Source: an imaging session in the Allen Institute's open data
# A wandering eye rewrites V1's picture code, while higher visual areas keep much of theirs

The mouse in this session had nothing to do. Head-fixed on a running wheel, it sat mostly still while eight photographs flashed on a screen for an hour. About once a minute its resting eye jumped sideways, nearly always in the same direction, and then crept back. The pictures stayed in place on the screen, but they slid to and fro across the retina.

That habit exposed a sharp difference between cortical areas. In primary visual cortex (V1), the same photograph seen from the two ends of the eye's range excited largely different sets of neurons. In the anteromedial area (AM), several steps up the visual hierarchy, largely the same neurons answered at both ends. The session shows, within one animal, a code tied closely to the retina alongside a code that tolerates a shift.

## The circuit and the experiment

V1 receives signals from the retina through the thalamus and passes them to a ring of higher areas. Anatomical work places the lateromedial area (LM) just above V1, the anterolateral area (AL) above that, and AM higher still. Receptive fields, the patches of the visual field that cells respond to, generally grow along this sequence (D'Souza and colleagues, 2022).

Excitatory neurons in all four areas were imaged together, about 11 times a second, in a four-month-old female expressing the calcium indicator GCaMP6f. They lay 167 to 277 µm deep, roughly layer 2/3, with one depth each in V1 and LM and two each in AL and AM. Without likely duplicates there were 554 cells: 136 in V1, 65 in LM, 146 in AL and 207 in AM.

The mouse had been trained to report picture changes for water, but this was a passive replay without rewards. This set of pictures was fairly new to it, having appeared in two earlier sessions. Each flash lasted a quarter of a second and was followed by half a second of grey. A picture repeated in a series lasting about nine seconds before another replaced it. There were 353 such changes, and 209 flashes were skipped. Five minutes of grey screen came before and after, and a short repeated film ended the session. The mouse was still for 76% of the flashes and ran for 19%.

Responses were sparse. At least one picture reliably drove 229 cells: 60% of those in V1, 54% in LM, 21% in AL and 39% in AM. Of these driven cells, 58% answered only one picture. Many of the others were visual cells too, since 123 of the remaining 325 responded reliably to the film, seen mostly while running.

## Eye position switches V1 cells on and off

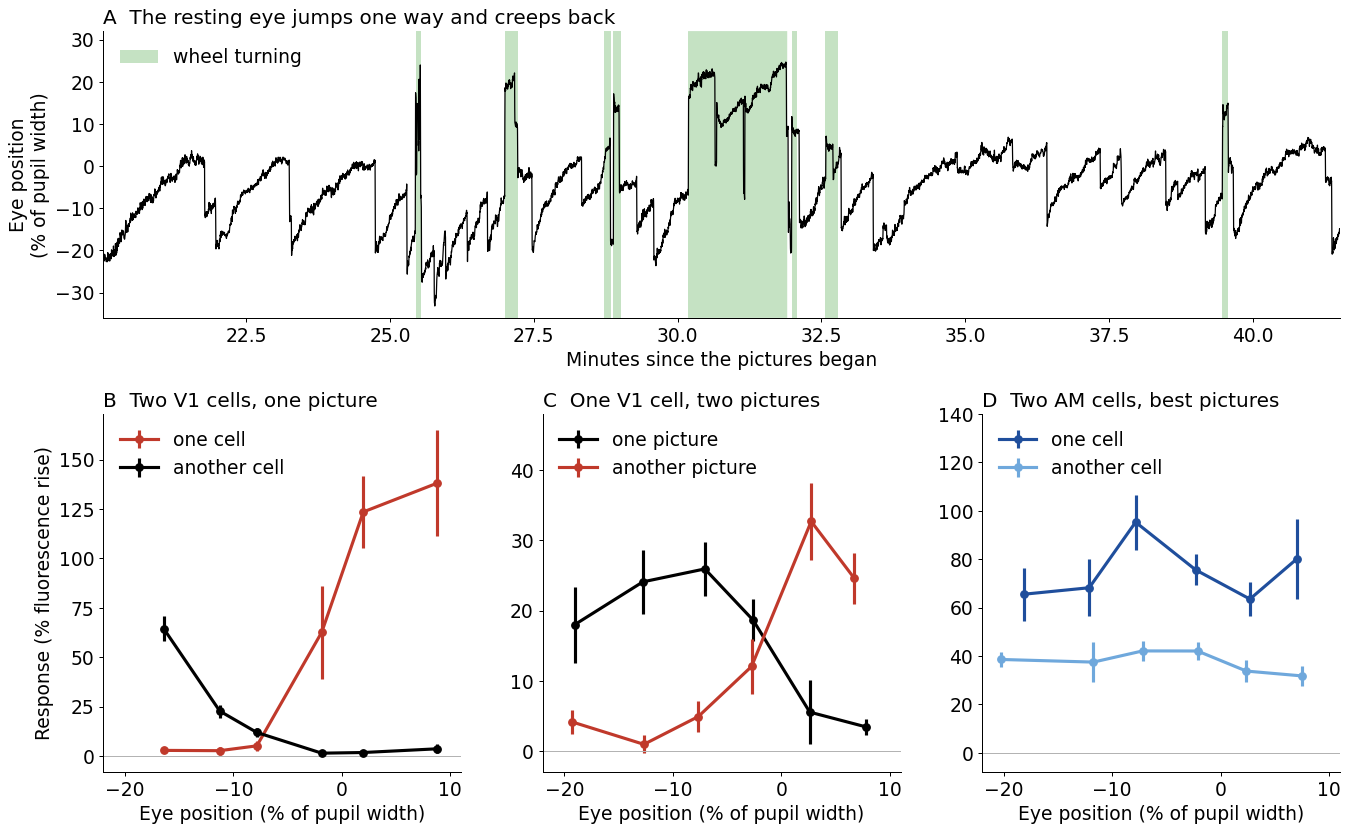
The resting eye traced a sawtooth (panel A). Of 44 saccades, or rapid eye jumps, made while the wheel was still, 42 went the same way. In 40 of 42 long quiet intervals the eye drifted the opposite way, undoing a little over half of a jump in 30 seconds. Eye position is given here relative to the width of the resting pupil, because it was not calibrated in degrees. A typical jump was 15% of that width, and the resting range spanned about 30%.

This was enough to turn V1 cells on and off. One cell's fluorescence rose by about 140% to its best picture with the eye at one end of its range, and by 3% at the other. Another cell preferred the same picture from the opposite side (panel B). A third exchanged one favourite picture for another as the eye moved (panel C). Two AM cells, by contrast, responded throughout (panel D).

These are especially clear examples, but the effect was common. In 39 of the 82 driven V1 cells, responses at rest depended on eye position beyond any effect of pupil size, repetition or elapsed time. About four would pass by chance. Across all 82, responses on a cell's better side were 3.4 times those on its worse side, with the side chosen on separate trials. Single flashes nevertheless remained noisy. Eye position predicted on average only about 4% of their variance, though it reached 51% in one cell, and pupil size predicted 1% or less.

Arousal is the obvious rival, because the pupil tended to be wider just after a jump. Allowing also for brain movement and time since the last jump left about 30% of driven V1 cells sensitive to eye position. And the 39 did not rise and fall together: 16 preferred one side and 23 the other. More tellingly, the preferred side belonged to the pairing of cell and picture. Among 38 V1 cells that answered at least two pictures, the dependence on eye position repeated well across separate showings of one picture (correlation 0.80) and did not carry over to the cell's second picture (−0.15). A change in excitability, a shift of focus or a general eye-position signal should have affected both pictures alike.

The probable mechanism is simple. A V1 cell has a small receptive field, and moving the eye brings a particular edge or texture into it or carries it away. As this predicts, the V1 pattern shifted with the eye in 36 of 42 resting saccades. The shift was present from the first flash after the jump and persisted through the following flashes.

## Higher areas keep much of their code when the eye moves

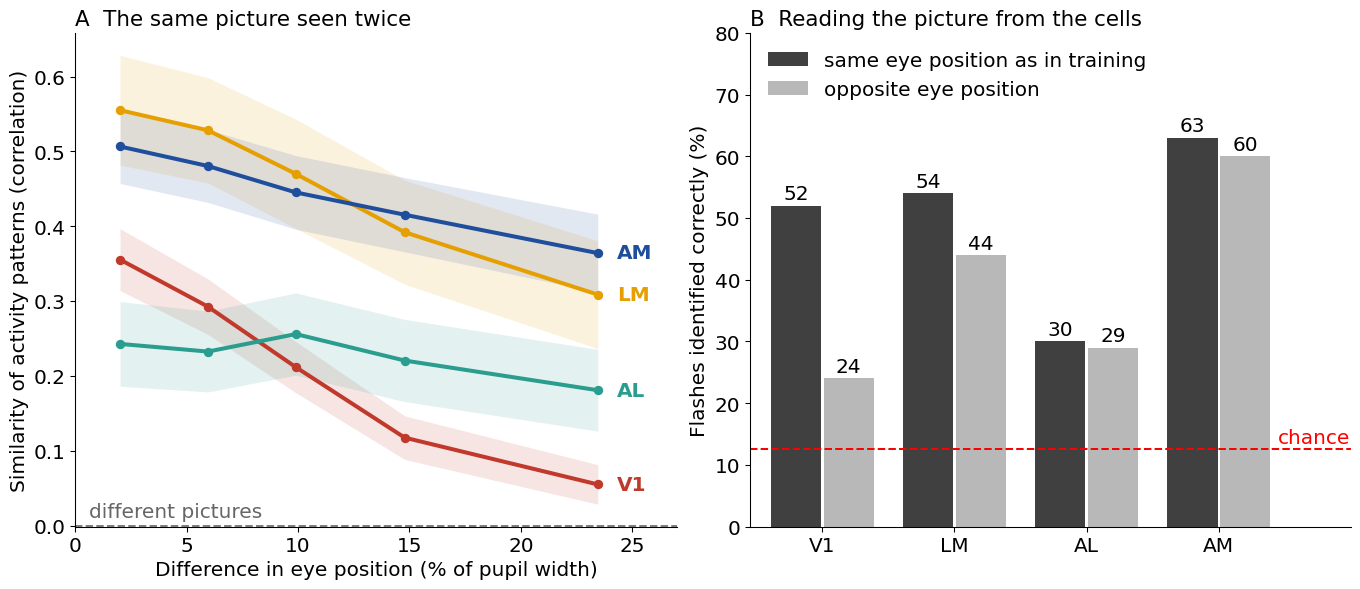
Two series of the same picture, seen from nearly the same eye position, evoked V1 patterns that correlated at 0.36 (panel A; shading shows standard errors). When the eye positions differed by about a quarter of a pupil width, the correlation was 0.06, against about zero for two different pictures. Over the same displacement LM fell from 0.56 to 0.31, AL from 0.24 to 0.18, and AM from 0.51 to 0.36. Tolerance was thus partial. Eye position affected 14 of 35 driven cells in LM, nearly V1's share, and 18 of 81 in AM, but more gently. The better side beat the worse by 1.8 times in LM, 1.4 in AL and 1.5 in AM, against V1's 3.4.

This matters for any circuit that has to identify the picture. A simple readout, trained with the eye on one side, named the picture from a single flash of V1 activity 52% of the time, where chance is 12.5% (panel B). With the eye on the other side it managed 24%. LM dropped from 54% to 44%, and AM only from 63% to 60%. AL carried less information but kept it, at 30% and 29%. Of their performance above chance, V1 retained 29%, LM 76%, and AL and AM more than 90%.

AM did not achieve this by responding to everything. Its driven cells were as choosy as V1's, with 58% answering just one picture against 54%. Nor was it a matter of cell numbers, since the contrast held with 30 driven cells from each area. AM's deeper field alone scored 61% against 32% for the shallower one, but only because it held more driven cells. Both depths tolerated the shift.

V1's code was quite stable against other disturbances. With eye position matched, its readout lost only two or three percentage points between narrow and wide pupils, or between the early and late parts of the hour. Showings more than half an hour apart, with the eye in the same place, still correlated at 0.34. Showings less than ten minutes apart, with the eye displaced, correlated at 0.07. The collapse was also there with pupil size matched, and it appeared for all eight pictures.

Tolerance to position is known to build up along the lateral visual areas of the rat (Tafazoli and colleagues, 2017). Here it appears under the animal's own eye movements, and strongly in AM, which is usually grouped with the areas serving motion and action. The likely cause is convergence: a cell that pools inputs from many neighbouring locations keeps its drive when one input hands over to the next. This need not amount to recognising objects. Large receptive fields that prefer coarse patches of light and dark would behave in the same way, and this session cannot separate the two.

## The eye divides V1 into apparent teams

Cells driven by the same picture shared little of their flash-to-flash variability. Their average correlation was 0.03 to 0.05 within an area and 0.01 to 0.04 between areas.

In V1 that small average concealed two opposed groups for a given picture. Among cells clearly sensitive to eye position, pairs preferring the same side correlated at 0.14, and pairs preferring opposite sides at −0.04. This looks like two assemblies that compete. Once eye position was accounted for, however, the values became 0.09 and 0.04, and the antagonism was gone. Accounting for pupil size instead closed much less of the gap.

The apparent competition therefore needs no mutual inhibition. The two groups probably take turns because the eye supplies their preferred features in turn. The remaining excess among same-side cells might reflect common inputs or unmeasured eye movements. Evidence for self-sustaining assemblies was weak: on the grey screen, V1 cells with the same best picture were hardly more correlated than cells with different ones (0.021 against 0.019).

## Running raises the gain and also moves the eye

Running came in a few long bouts, and displaced the eye in the direction opposite to the resting jumps. For two thirds of running flashes it lay beyond its usual resting range. Running thus changed both the state of the cortex and the image it received.

With eye position matched, running multiplied the average response to a cell's best picture by 2.2 in V1, 2.1 in LM and 1.6 in AM. AL's factor of 1.4 was less certain. A gain increase during locomotion is well known in mouse V1, and is usually attributed to neuromodulators and to release from local inhibition.

Eye position made little difference to V1's average gain, but it changed which cells seemed to benefit. Taken at face value, running cut the response by more than half in 28% of driven V1 cells. With eye position matched, that share was 10%. No comparable drop occurred in AL or AM. Many V1 cells that appeared to be suppressed by running had probably just lost sight of their preferred feature.

## In the quietest state, flashes leave an echo

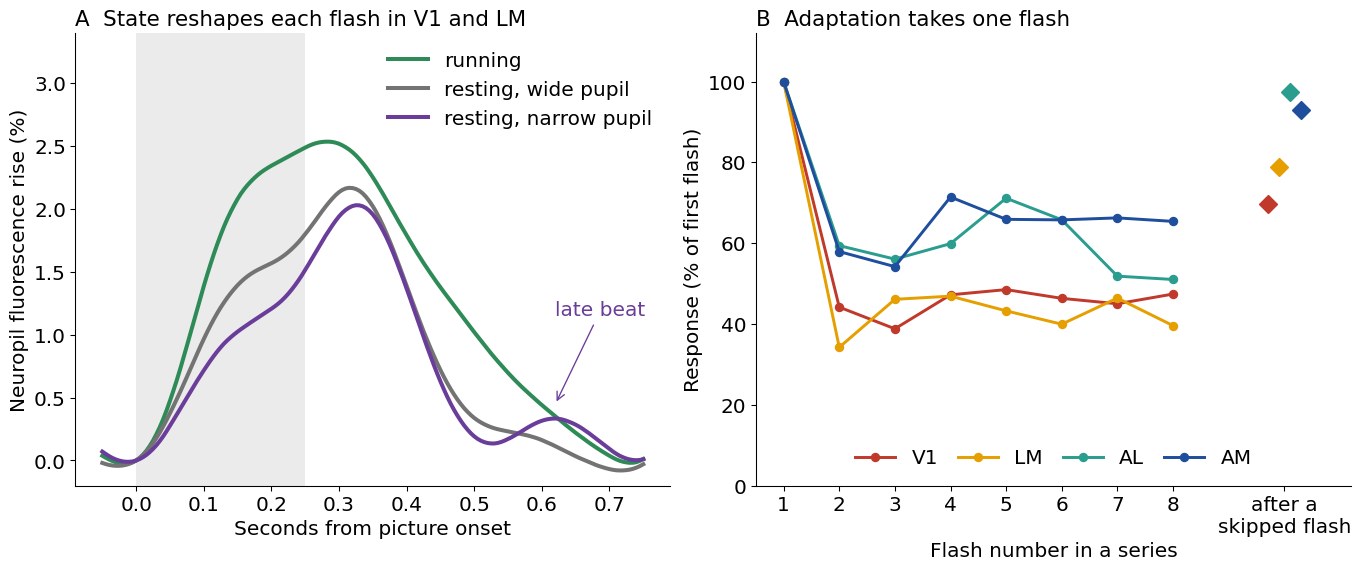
State also altered the time course of the response. This was clearest in the neuropil, the mesh of axons and dendrites between cell bodies, which reports pooled local activity (panel A pools V1 and LM; grey marks the picture). During running, V1's neuropil reached half its peak in about 105 ms and made one smooth wave. At rest with a narrow pupil it took about 175 ms, with a second surge as the picture disappeared.

In that quiet state V1 and LM then produced an extra beat, which was weaker in AM and unclear in AL. It peaked 0.62 seconds after picture onset, 0.3 seconds after the main peak, while the screen was blank. It was small, about a tenth of the main response. It followed all eight pictures, faded when the pupil was wide and vanished during running. It also grew as the eye drifted back, about as strongly as it did with a narrowing pupil. It had no counterpart in brain movement and was not detectable after a skipped flash, so it needed a picture to set it off. A handful of cell bodies in V1, LM and AM showed it beyond their surrounding neuropil.

The spacing fits the 3 to 5 Hz rhythm that visual stimuli can evoke in awake mouse V1, and that involves the thalamus (Einstein and colleagues, 2017; Nestvogel and McCormick, 2022). A reasonable guess is that, at low arousal, the loop between thalamus and cortex rebounds after a flash. Only one extra cycle was clear, however, so a delayed response to the picture's disappearance remains possible.

## Adaptation is fast over seconds and mild over the hour

Adaptation to a repeated picture was nearly complete after one flash (panel B above). At rest, the inferred firing of driven cells fell to 48% of its initial level on the second flash and stayed near 52% thereafter. The plateau lay between about 40 and 65% in every area and was highest in AM, so adaptation did not deepen up the hierarchy. Individually, 46 cells clearly weakened with repetition and only five strengthened.

Recovery was also quick. One skipped flash, which lengthened the blank from 0.5 to 1.25 seconds, restored the response to 83% of its initial size, although the picture was the same. AL and AM recovered almost fully, whereas V1 regained only about half of its loss. Much of the large response to a changed picture may therefore come from its arriving through rested inputs. Short-term synaptic depression or briefly lingering inhibition would both fit, but a skipped flash is itself unexpected, so surprise is not ruled out.

Between the first and last 20 minutes, with eye position and pupil size accounted for, inferred firing to the best picture fell by about a quarter in V1 and AM and a third in LM. AL's decline was uncertain. The declines were smaller, 8 to 27%, when measured directly as fluorescence. Resting brightness fell by 1 to 7%, so optical fading may contribute, but slow habituation to these recently introduced pictures is plausible.

## Cells that work between the pictures

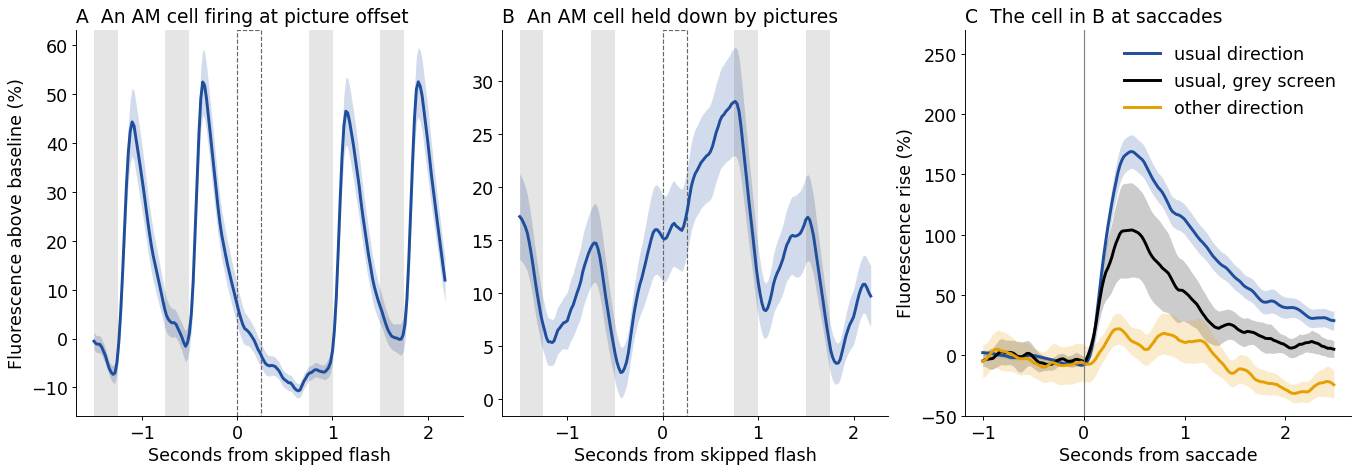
Seventeen cells dimmed reliably while a picture was on (grey bars), and 12 of them were in AM. Calcium imaging would miss inhibition in any cell that was already silent.

Skipped flashes (dashed boxes) revealed that the dip had two different causes. Seven cells lost their activity in the following blank when the flash was skipped (panel A). They were responding late, or to the picture's disappearance, and their dip was at least partly the decay of the previous response. Three cells, all in AM, instead kept climbing until the next picture knocked them down (panel B). These behave like cells with a standing drive that each picture interrupts, perhaps through local inhibitory neurons. The other seven could not be classified.

Across the whole population, only 11 cells were more active during a skipped flash than during a real one, while 158 were less active. The excitatory cells gave no widespread signal that an expected picture was missing.

## Some cells fire when the eye jumps

Saccades, counting those made during movement, brightened 65 cells, where fewer than one would be expected by chance. Much of this came from the surrounding neuropil, and stricter allowances for it left between 17 and 39 cells, or 3 to 7%. They occurred in all four areas, but the clearest lay mostly in AL and AM, the areas least affected by where the eye pointed.

Seventeen of the 39 preferred the usual direction of the resting jumps, and two preferred the reverse. Reverse jumps came almost only with wheel movement, but the bias held when both directions were compared during movement. The AM cell held down by pictures in panel B was a striking case (panel C above). It brightened by about 170% after saccades in the usual direction, reaching half its peak in 0.2 seconds, and hardly responded to the opposite ones. As a group, the saccade cells responded as strongly to the 16 saccades made on the grey screen as to those made among pictures. A photograph sweeping over the retina was therefore unnecessary.

A large survey found saccade responses in about 9% of mouse visual cortical neurons (King and colleagues, 2023). In V1, a direction-specific, non-visual saccade signal is known to arrive from the pulvinar nucleus of the thalamus (Miura and Scanziani, 2022). The same route is a plausible source here. However, the screen's edges still swept the retina, and even resting saccades came with a slight shift of the brain, so the cells might instead report an accompanying body movement.

## What the session adds

These results come from one mouse, with one small patch of each area, and the patches may have viewed different parts of the photographs. The exact ranking of the higher areas is therefore tentative. The firm result is the contrast with V1. Small eye movements in a resting, head-fixed animal largely replaced the set of V1 cells representing a picture, and produced effects that resembled an unstable code, competing assemblies and suppression by running. During the same flashes, AM's cells went on identifying the picture almost equally well from either side.

